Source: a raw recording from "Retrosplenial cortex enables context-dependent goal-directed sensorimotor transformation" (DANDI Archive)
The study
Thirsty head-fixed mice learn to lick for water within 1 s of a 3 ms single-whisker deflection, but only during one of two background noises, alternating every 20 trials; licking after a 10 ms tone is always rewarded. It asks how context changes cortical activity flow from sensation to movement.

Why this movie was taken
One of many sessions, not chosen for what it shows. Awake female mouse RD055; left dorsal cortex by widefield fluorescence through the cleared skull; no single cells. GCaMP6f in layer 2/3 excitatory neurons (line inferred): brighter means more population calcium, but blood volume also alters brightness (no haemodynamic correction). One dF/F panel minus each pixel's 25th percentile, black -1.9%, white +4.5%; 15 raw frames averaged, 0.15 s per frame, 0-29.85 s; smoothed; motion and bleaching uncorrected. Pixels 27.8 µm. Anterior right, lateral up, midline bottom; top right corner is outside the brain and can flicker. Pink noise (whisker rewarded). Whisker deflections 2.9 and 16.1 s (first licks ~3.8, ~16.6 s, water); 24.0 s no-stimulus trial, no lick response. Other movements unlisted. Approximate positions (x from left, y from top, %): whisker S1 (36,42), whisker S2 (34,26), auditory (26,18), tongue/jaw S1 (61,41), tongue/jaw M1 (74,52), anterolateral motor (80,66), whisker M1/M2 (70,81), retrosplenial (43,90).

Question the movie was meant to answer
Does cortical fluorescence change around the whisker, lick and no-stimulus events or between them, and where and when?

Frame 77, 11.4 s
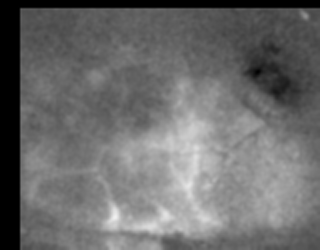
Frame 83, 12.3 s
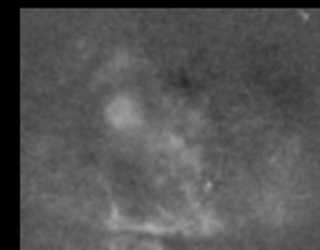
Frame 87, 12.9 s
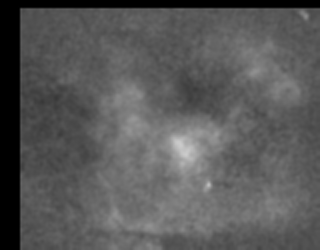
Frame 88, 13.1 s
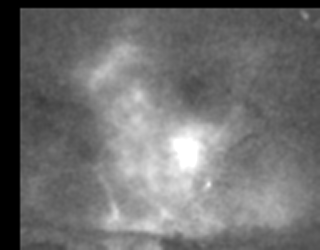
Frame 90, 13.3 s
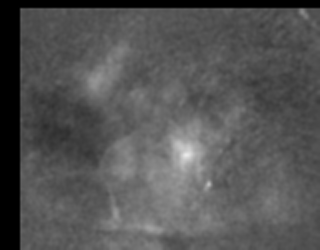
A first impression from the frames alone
Posterior cortex and limb S1 repeatedly move in opposite directions. Frames: posterior cortex is dark while limb S1 is raised at 8.4, 9.3, 13.3-13.5 and 17.0 s. At 24.6 and 27.2 s limb S1 and its surroundings are dark while cortex behind whisker S1 is raised. The 3.3, 11.4 and 25.2 s events do not fit, since posterior cortex rises diffusely with them. Established: locomotion and arousal often raise activity in mouse visual cortex, so posterior dimming during probable movement is not the simplest expectation. Inference: some movements may suppress posterior networks, or cortex may alternate between a body state and a posterior state. Blood redistribution is the main alternative.

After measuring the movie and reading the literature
No fixed see-saw between limb and posterior cortex
In this mouse the back of the cortex sometimes dims while limb cortex is bright, but it was clearly dim at only 2 of 11 limb peaks, and over the clip the two areas opposed each other no more often than chance predicts.

The decisive tests of cause, haemodynamic correction and splitting by movement, could not be run. What can be tested is whether the two areas oppose each other.

Individual episodes are real. At 8.4, 9.3, 13.3-13.5 and 17.0 s posterior cortex lies 0.5-1.2% below its low baseline while forelimb cortex is 1.3-2.6% above. By 13.8 s both are low, and the reversals at 24.6 and 27.2 s are weak.

These episodes do not make a rule. Posterior cortex is clearly low at 2 of 11 limb peaks and clearly high at 4. The raw correlation is +0.14, or +0.29 without slow trends; no 10 s window and no tested posterior or limb region gives a negative value. Opposite states fill 48 of 200 frames, against 46 expected after shifting one trace in time, and four thresholds agree. The same analysis finds limb-M2 coupling of +0.81.

In four other GCaMP clips, one from the same mouse, raw correlations are +0.40 to +0.77 and opposite states are rarer than chance. At limb peaks in these clips posterior cortex is low at 6 of 44 and high at 28 of 44.

Some measurements go against me. After removing the mean signal the correlation is -0.67, below every time shift, and still -0.49 when the mean excludes both areas. A negative residual of this second kind appears in 2 of 5 GCaMP movies. It also appears in the single GFP movie (-0.37), where calcium cannot be the cause. A lagged trough of -0.26 falls short of significance (p = 0.06). Brief limb-high/posterior-low runs occur in all four other GCaMP clips and in GFP. A hidden opposition is therefore not excluded.

Posterior cortex dips 6-14 times per clip, with limb cortex on average lower, not higher; this exceeds chance in 3 of 5 GCaMP movies. I infer local pauses in activity, but the GFP movie dips too, and neither speed nor texture separates calcium from blood.

A short excerpt with few events, uncorrected blood volume, and a per-pixel baseline that decides what looks dark could together produce the impression.

In the passages I read, the source paper does not test this pairing; its seeds include no limb or visual area. The nearest paper, PMC5883328, already shows running depolarising limb cortex while hyperpolarising whisker S1 and visual area LM. PMC12119086 shows that blood-related signals can match sensor signals in size.

Conclusion: isolated episodes confirmed; repeated opposition not supported in these 30 s clips, and nothing new is demonstrated.

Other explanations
Probabilities exclude each other and add to 100% with the best explanation.

1. Blood volume or brain motion as main cause of the opposite episodes, about 20%. For: no correction here; at 17.0 s bright vessels stand against dark parenchyma (a check pictures); GFP posterior SD 0.73% against 0.59%, steepest 0.3 s fall -1.35 against -1.54, and 5 limb-high/posterior-low runs in GFP; fine texture of dimming at frame-noise level in both. Against: the averaged GFP dip map has edge darkening unlike the posterior disc of 16214562. One GFP mouse only.

2. Movement- or arousal-linked suppression of posterior areas, about 15%. For: 8.4, 9.3 and 17.0 s; residual r = -0.67; lag trough p = 0.06; published opposite-sign effects of running. Against: 3.3, 11.4 and 25.2 s rise together; no average posterior change at 11 limb peaks; no movement record.

3. Alternation between a body state and a posterior state, about 5%. Against: state quadrants are about equal, 23/25/20/28 frames.

Baseline choice adds to how dark 24.6 and 27.2 s look, since limb is only 0.1-0.4% below its own 25th percentile there.

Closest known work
- PMC5883328 (Shimaoka et al. 2018; opened in passages). Nearest. Widefield voltage imaging of left cortex: running goes with depolarisation in limb sensorimotor cortex and hyperpolarisation in whisker S1 and visual area LM; V1 depolarises, then hyperpolarises. Same: opposite signs in limb and some posterior areas. Differs: voltage, many sessions, running measured; haemodynamic signals there were uniformly negative with running speed. Left as new by this clip: nothing demonstrated.
- PMC12119086 (opened in passages). GFP changes comparable to sensor signals and spatially heterogeneous; V1 layer 2/3 GFP rises at locomotion onset and falls with gratings. Same: the confound. Differs: no limb area in what I read.
- PMC8285666 (opened in passages). Task-evoked deactivation of orofacial cortex; negative intrinsic signals in visual cortex about 1 s after a visual stimulus, also in tdTomato mice. Differs in area and trigger.
- PMC7869084 (opened in passages). fMRI in lightly anaesthetised mice; anticorrelation of DMN-like/sensory and lateral cortical networks. Differs in method, state and networks.
- PMC5328594 (opened in passages). Spontaneous cortical motifs; seed maps after global signal subtraction. No limb-posterior opposition in the passages.

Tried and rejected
- Sustained raw anticorrelation: not found in raw, high-pass, differenced or windowed correlations, 24 posterior and 7 limb ROI choices, or four thresholds.
- Limb peaks suppress posterior cortex: mean local change -0.01, within the null; 2 of 11 peaks low.
- Posterior dips coincide with limb rises: mean limb change at dips is negative in all movies, outside the null in 3 of 5 GCaMP movies and in GFP.
- Mean regression as proof of neural opposition: significant here, but random pairs are also negative and GFP gives -0.62.
- Fall speed, and vessel-scale texture of the dimming, as tests of calcium against blood: neither discriminates.
- Processing: the percentile subtraction shifts each pixel by a constant and cannot change correlations, but it sets what looks dark. Display clipping touches 1 limb-ROI and 0 posterior-ROI frames at the floor. Averaging to 0.15 s hides faster order. A 30 s excerpt holds few events, so it can make coincidences look like a pattern.

